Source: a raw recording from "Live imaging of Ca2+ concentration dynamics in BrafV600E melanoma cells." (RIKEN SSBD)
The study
The authors ask what triggers Ca2+ transients in mouse tumour cells, which they use as a proxy for prostaglandin E2 secretion. The collection holds intravital two-photon movies of tumours, wide-field movies of cultured cells given thromboxane receptor agonists, and whole-mouse bioluminescence.

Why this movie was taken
It is one of several intravital recordings under different tumour and host conditions; this one is a parental BrafV600E melanoma one day after implantation ("N2" probably means a second replicate). The subcutaneous tumour is imaged at 930 nm in a skin flap of an anaesthetised mouse, with no stimulus or drug recorded. Green: GCaMP6s in the tumour cells, brighter when cytosolic Ca2+ rises; steady brightness may reflect expression or autofluorescence. Blue: second-harmonic signal, mainly collagen. Channel identities are inferred. There are 31 frames, one every 60 s, over 30 min; the field is about 212 µm wide (0.414 µm per pixel). Each frame is a maximum projection of 3 planes 5 µm apart, lightly smoothed, at fixed contrast. Events under a minute can be missed or fill one frame. Tissue motion and focus drift are uncorrected. A third, unlabelled channel is not shown.

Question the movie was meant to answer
Does GCaMP6s signal in tumour cells change over 30 min without a recorded stimulus one day after implantation, and if so, where and when?

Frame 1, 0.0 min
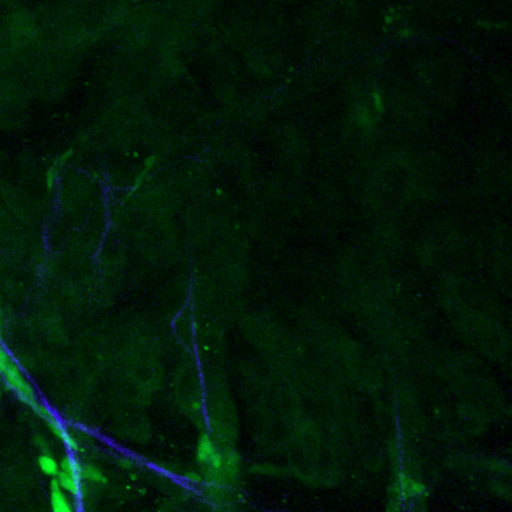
One day after implantation, BrafV600E melanoma cells sit in host tissue that is already cellular: broad dim bodies, a few with dark round centres that are probably nuclei, fill much of the space between thin fibrils. They could be tumour cells at rest, nearly invisible because cytosolic Ca2+ is low, or autofluorescent host cells. Strong signal in the GCaMP6s channel is confined to a few bodies packed beside a thick, branching collagen bundle: some are stretched along the fibre and others are compact, so the collagen is probably serving as a scaffold. Fainter, slender cells or processes lie along thin fibrils elsewhere, and the small puncta may be debris.

A resting cell keeps cytosolic Ca2+ near 100 nM by pumping it out or into the endoplasmic reticulum. In many cells, Gq-coupled receptors such as the thromboxane receptor produce IP3, which opens the store. The Ca2+ rise can activate cytosolic phospholipase A2, freeing arachidonic acid that cyclooxygenases and PGE synthases convert to PGE2 (PMC10945702). That link is why the authors treat transients as a proxy for PGE2 secretion, which this movie does not measure.

The recording asks whether these cells fire without a recorded stimulus. For now, the bright bodies may hold raised Ca2+, carry more sensor or be autofluorescent; only a rise and fall within a stationary cell would distinguish a transient.

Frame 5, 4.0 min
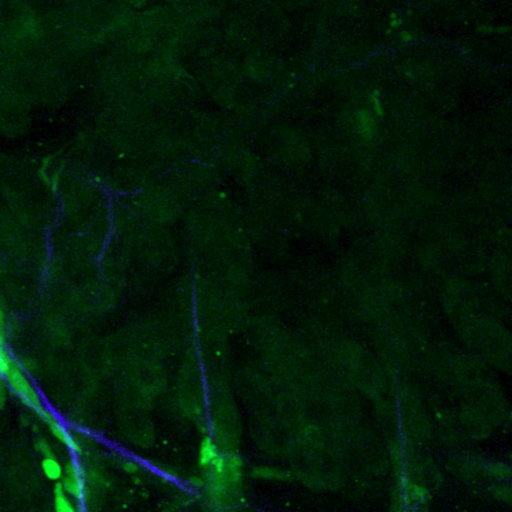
A small group of melanoma cells probably fires a brief Ca2+ transient. At 1 min, a round cell about 15 µm across, a touching spindle-shaped neighbour and, a short gap away, a small tapered cell or process light up where almost no signal was visible before, and by 2 min they are back at background. Their dim centres fit a cytosolic sensor largely excluded from nuclei. A collagen loop comes and goes between frames, but the dim cells next to the group keep the same pattern at 0, 1 and 2 min, and the group stays dark at 3 and 4 min, when the loop is hidden just as at 1 min. A focus shift is therefore a weak explanation.

Cells rising within the same minute could reflect a shared paracrine signal, which could also reach the tapered cell across the gap, or coupling through gap junctions where they touch; one frame cannot show which cell led. Store release followed by pumping could produce this speed.

The dark area therefore holds sensor-bearing cells that are nearly invisible at rest. The compact bodies beside the thick collagen stay bright without a clear pulse, so they may carry more sensor or be autofluorescent.

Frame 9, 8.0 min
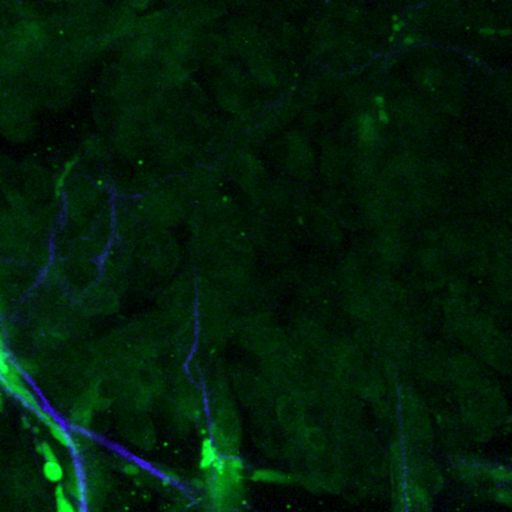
The melanoma cells are mostly quiet over these four minutes: no cell repeats the sharp rise and fall seen at 1 min, and the cells that fired then stay dark. If that was a transient, the group does not refire at the times sampled, although sub-minute events could be missed.

One possible exception is an irregular cell at the fork of the thick collagen. It is barely visible at 4 to 6 min, then brightens modestly at 7 and 8 min. A slow Ca2+ rise could do this, but neighbouring fibrils bend, break or lengthen in the same frames, so tissue motion or a depth change could equally have brought the cell into view.

Several dim patches now resolve into bodies about 20 µm wide with dark round centres, probably nuclei; they could be resting tumour cells or autofluorescent host cells. The cluster at the base of the long fibril brightens gradually over the interval, without a pulse, as a slow depth drift would produce. The compact bright bodies remain steady, still favouring high sensor content or autofluorescence over firing.

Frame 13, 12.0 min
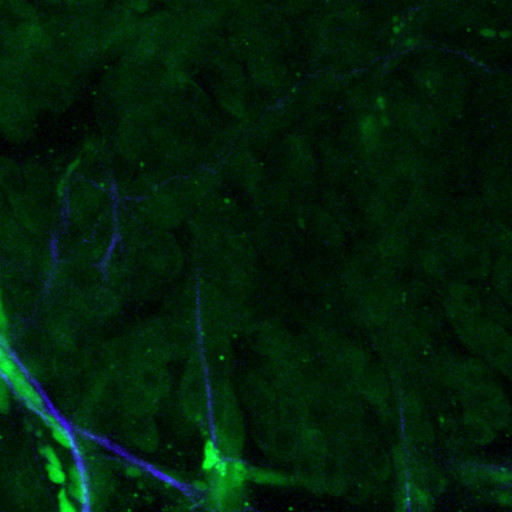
The melanoma cells show no convincing new Ca2+ transient, and the group that fired at 1 min stays dark. The irregular cell at the collagen fork fades between 8 and 9 min and remains faint. Pumping could clear Ca2+ that fast, but a nearby kinked fibril straightens in the same interval, so tissue movement or a depth change now looks the likelier cause of its earlier brightening.

The compact bright bodies beside the thick collagen change in two different ways. At 10 min a rod-shaped body jumps a few micrometres sideways and rods flare at the base of the long fibril, both for one frame only, while collagen elsewhere brightens too: a brief jerk and focus excursion, not signalling. In contrast, a rounded body about 8 µm across gives way at 10 min to a smaller oval that persists, lobed, to 12 min. That lasting change fits either a new optical section or a motile, autofluorescent host cell changing shape; shape alone does not show Ca2+ signalling.

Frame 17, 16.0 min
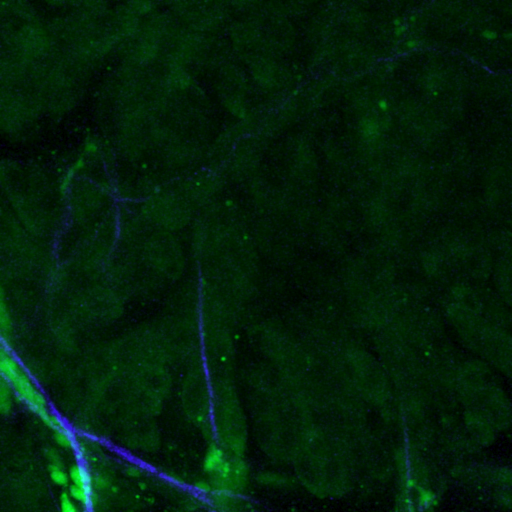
The melanoma cells stay quiet: no cell shows a sharp rise and return, and the group that fired at 1 min remains dark for a fifteenth minute. Any repeat firing here is therefore rare, or too brief for one-minute sampling.

The slower changes do not look like Ca2+ pulses. The bright cluster at the base of the long fibril softens and its elongated side arm fades over several minutes, while an irregular, branched body at the base of the neighbouring fibril becomes clearer from 13 min and stays visible. Two bodies pressed against the thick collagen bundle also brighten steadily, while the oval beside them dims somewhat. Opposite, sustained changes at several sites fit a gradual tilt or depth drift, though slow Ca2+ changes or moving cells remain possible.

At 15 min both fibrils kink at the same level, then straighten by 16 min, suggesting a brief tissue jerk during scanning, perhaps a breath. Earlier fibril bending was therefore probably motion too, not collagen remodelling.

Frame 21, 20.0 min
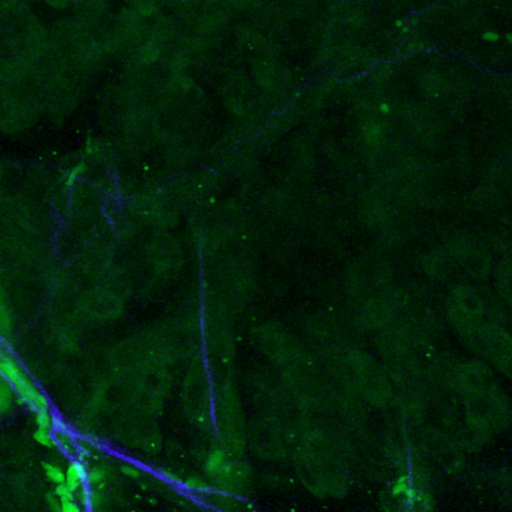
A melanoma cell probably fires a brief Ca2+ transient, and it is probably one that fired before. At 18 min a spindle-shaped cell about 20 µm long lights up in the dark area between the two long fibrils; its GCaMP6s signal is absent at 17 min and gone again at 19 min. Once the slow drift of the tissue is allowed for, it falls within 2 µm of the small tapered cell that lit up at 1 min, with its thin end pointing the same way, so this cell probably refires after 17 min of apparent rest. The surrounding dim cells keep the same pattern from 17 to 19 min, and a return to one place argues against a focus excursion or a passing cell.

The round cell and its touching neighbour, which lit up with it at 1 min, stay at background. The tapered cell can therefore fire without them, and each cell may need its own trigger, such as a local agonist reaching its receptors; shared input at 1 min remains possible.

The irregular cell at the collagen fork brightens again at 18 and 19 min, then fades by 20 min. Its signal again follows fibril bending, which favours motion over signalling. At 20 min the fork opens into several strands as the cluster at the long fibril's base dims, consistent with another depth change.

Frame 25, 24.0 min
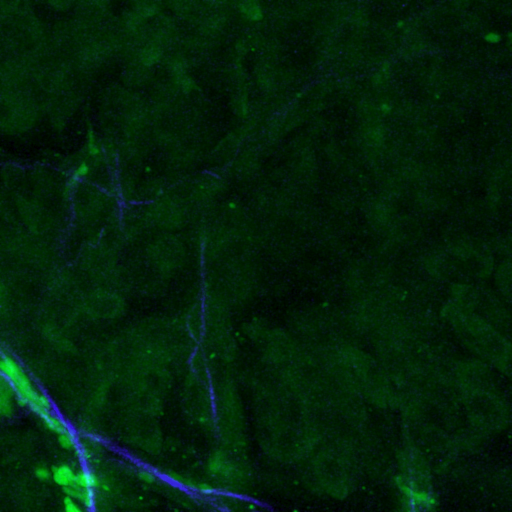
A round melanoma cell and the tapered, spindle-shaped cell or process touching it probably fire a brief Ca2+ transient. At 22 min their GCaMP6s signal rises far above its level at 21 min in the tissue between the two long fibrils, and by 23 min it is gone. The round body, about 12 to 15 µm across, has a dim centre that fits a nucleus largely excluding the sensor. The tissue is jerking in these minutes, with fibrils bent at both 22 and 23 min, but the cells around the pair keep the same brightness while the pair's own signal rises several-fold, so motion alone explains this poorly.

The pair lies about 45 µm from the centre of the group seen at 1 min, after drift is allowed for. These are therefore probably different cells, and spontaneous firing is not limited to one cluster. Contact again allows shared signalling, unless this is one cell with a long process.

A compact body across the thick collagen bundle gains signal from 21 to 23 min, too gradually for a pulse. At 24 min the compact bodies lie about 8 µm out of place for one frame, while an elongated cell and a patch far from the pair brighten faintly and the long fibril appears doubled, so motion or a depth shift is likely there.

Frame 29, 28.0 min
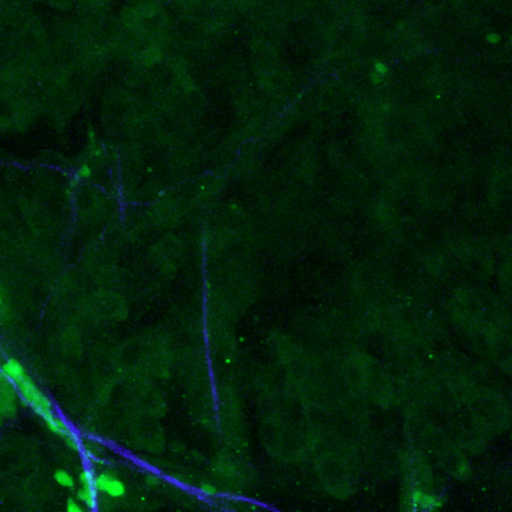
The melanoma cells return to quiet: none shows a clear one-frame pulse, and the pair that fired at 22 min stays dark through 28 min. If that was store release, the cells do not refire at the times sampled.

The compact bright bodies by the thick collagen snap back at 25 min by about 8 µm, undoing the displacement at 24 min, so that apparent rearrangement is a tissue jerk rather than migration. The body across the bundle, already visible before the jerk, continues its gradual brightening and resolves into a pair about 12 µm long by 27 to 28 min, beside a fine collagen side branch. Such slow emergence alongside a stationary bundle fits depth drift, though a host cell creeping into the section remains possible. Neither requires a Ca2+ rise.

Far from there, a small two-lobed body about 10 µm long, each lobe roughly 5 µm, becomes clearer from 26 min and is brightest at 28 min. A slow Ca2+ rise is possible, but its size and changing outline also fit a small host cell or fragment coming into focus. The elongated cell that brightened faintly at 24 min has faded by 25 min as the long fibril shifts, supporting motion there.

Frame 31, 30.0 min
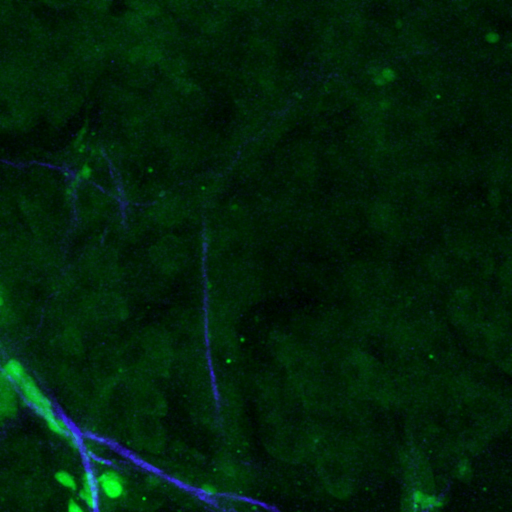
The melanoma cells end the recording quiet. No cell pulses at 29 or 30 min, and the pair that fired at 22 min stays dark for an eighth minute. Over 30 min the firing candidates are brief and sparse: a small group at 1 min, one cell at 18 min that was probably a member of that group, and a touching pair elsewhere at 22 min. Store release followed by rapid pumping could explain this pattern, but the trigger and any PGE2 release remain unseen. Beneath these events the whole field has brightened gradually, including its darkest gaps, so that trend is probably a change in optical conditions rather than a tissue-wide Ca2+ rise.

The small lobed body far from the thick collagen shifts by about 3 µm from 28 to 29 min, back to within 1 µm of where it lay at 27 min. A brief jerk explains that better than migration, although its lobes also change outline and a motile host cell remains possible. Beside the collagen bundle, the bright pair resolves by 30 min into a rounded body about 9 to 10 µm across with a dimmer shoulder, more like shape change or a new section than firing. The stretched cells along the fibre stay bright throughout, consistent with high sensor content or autofluorescence.

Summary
One day after implantation, BrafV600E melanoma cells lie in cellular, collagen-threaded tissue and mostly hold cytosolic Ca2+ low, so many are probably nearly invisible to GCaMP6s. Against this quiet background, brief signals appear at 1 min (a round cell, a touching spindle-shaped neighbour and a small tapered cell or process), 18 min (one spindle-shaped cell, probably that tapered cell again) and 22 min (a round cell touching a tapered cell or process, about 45 µm away). Each fills one frame and is gone in the next. Release of Ca2+ from the endoplasmic reticulum, followed by pumping, could work this fast. In the authors' scheme such a rise would promote PGE2 production, but neither PGE2 nor the trigger is visible here, and in cultured MDCK cells only about one transient in ten evoked a detectable PGE2-driven response (PMC10945702).

Stretched bodies along the thick collagen stay bright for 30 min, consistent with high sensor content or autofluorescence. Slower changes look optical or mechanical. The cluster at the long fibril's base brightens to about 10 min and then fades steadily to the end, as a structure drifting through focus would; compact bodies by the collagen emerge or dim over minutes and jump briefly when the tissue jerks.

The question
The movie answers partly. GCaMP6s signal probably does change without a recorded stimulus, but rarely: three candidate events at 1, 18 and 22 min, all among dim cells away from the thick collagen. Focus shifts explain none of them well. The surrounding cells keep their pattern at 1 min and especially at 18 min, and the 18 min flash returns to the tapered cell's drift-corrected position. The 22 min event falls in jerking tissue, but its neighbours keep their brightness while the pair rises several-fold and is dark a minute later. The gradual brightening of the whole field includes its darkest gaps, so it is not evidence of a Ca2+ rise. One-minute sampling cannot give duration, order of firing or a true rate: in an untreated parental tumour from this collection sampled every 6 s, most candidate signals stay above half-maximum for a minute or less, so shorter events are probably missed here. Uncorrected motion prevents confident reading of slow brightening, as at the collagen fork at 7–8 and 18–19 min.

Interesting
1. The tapered cell probably fires twice, 17 min apart, first with two neighbours and then without them. That suggests some cells are more excitable or sit near a persistent source of agonist, and that coupling does not always carry the signal across. Touching cells do light up together at 1 and 22 min, although the 22 min pair could be one cell with a long process. Confidence is moderate that the cell is the same, low on the mechanism. Imaging every second or so, with and without gap-junction or thromboxane-receptor blockers, would test this.

2. Compact bodies beside the thick collagen change outline within minutes, notably from 10 min, and a body across the bundle emerges gradually from about 18 min. They could be leukocytes drawn by implantation or flap surgery, but the 8 µm shift at 24 min reverses at 25 min and depth drift explains much of the rest. Confidence in motility is low. A myeloid reporter, autofluorescence in tumours without GCaMP6s, and deeper image stacks would distinguish these.

3. Large dim bodies with dark round centres fill much of the tissue. If they are resting melanoma cells, the active fraction is very small; they could instead be host cells. Confidence is moderate that they are cells, low on identity. A Ca2+-independent tumour marker would identify them, and an ionophore at the end would show which carry a working sensor.

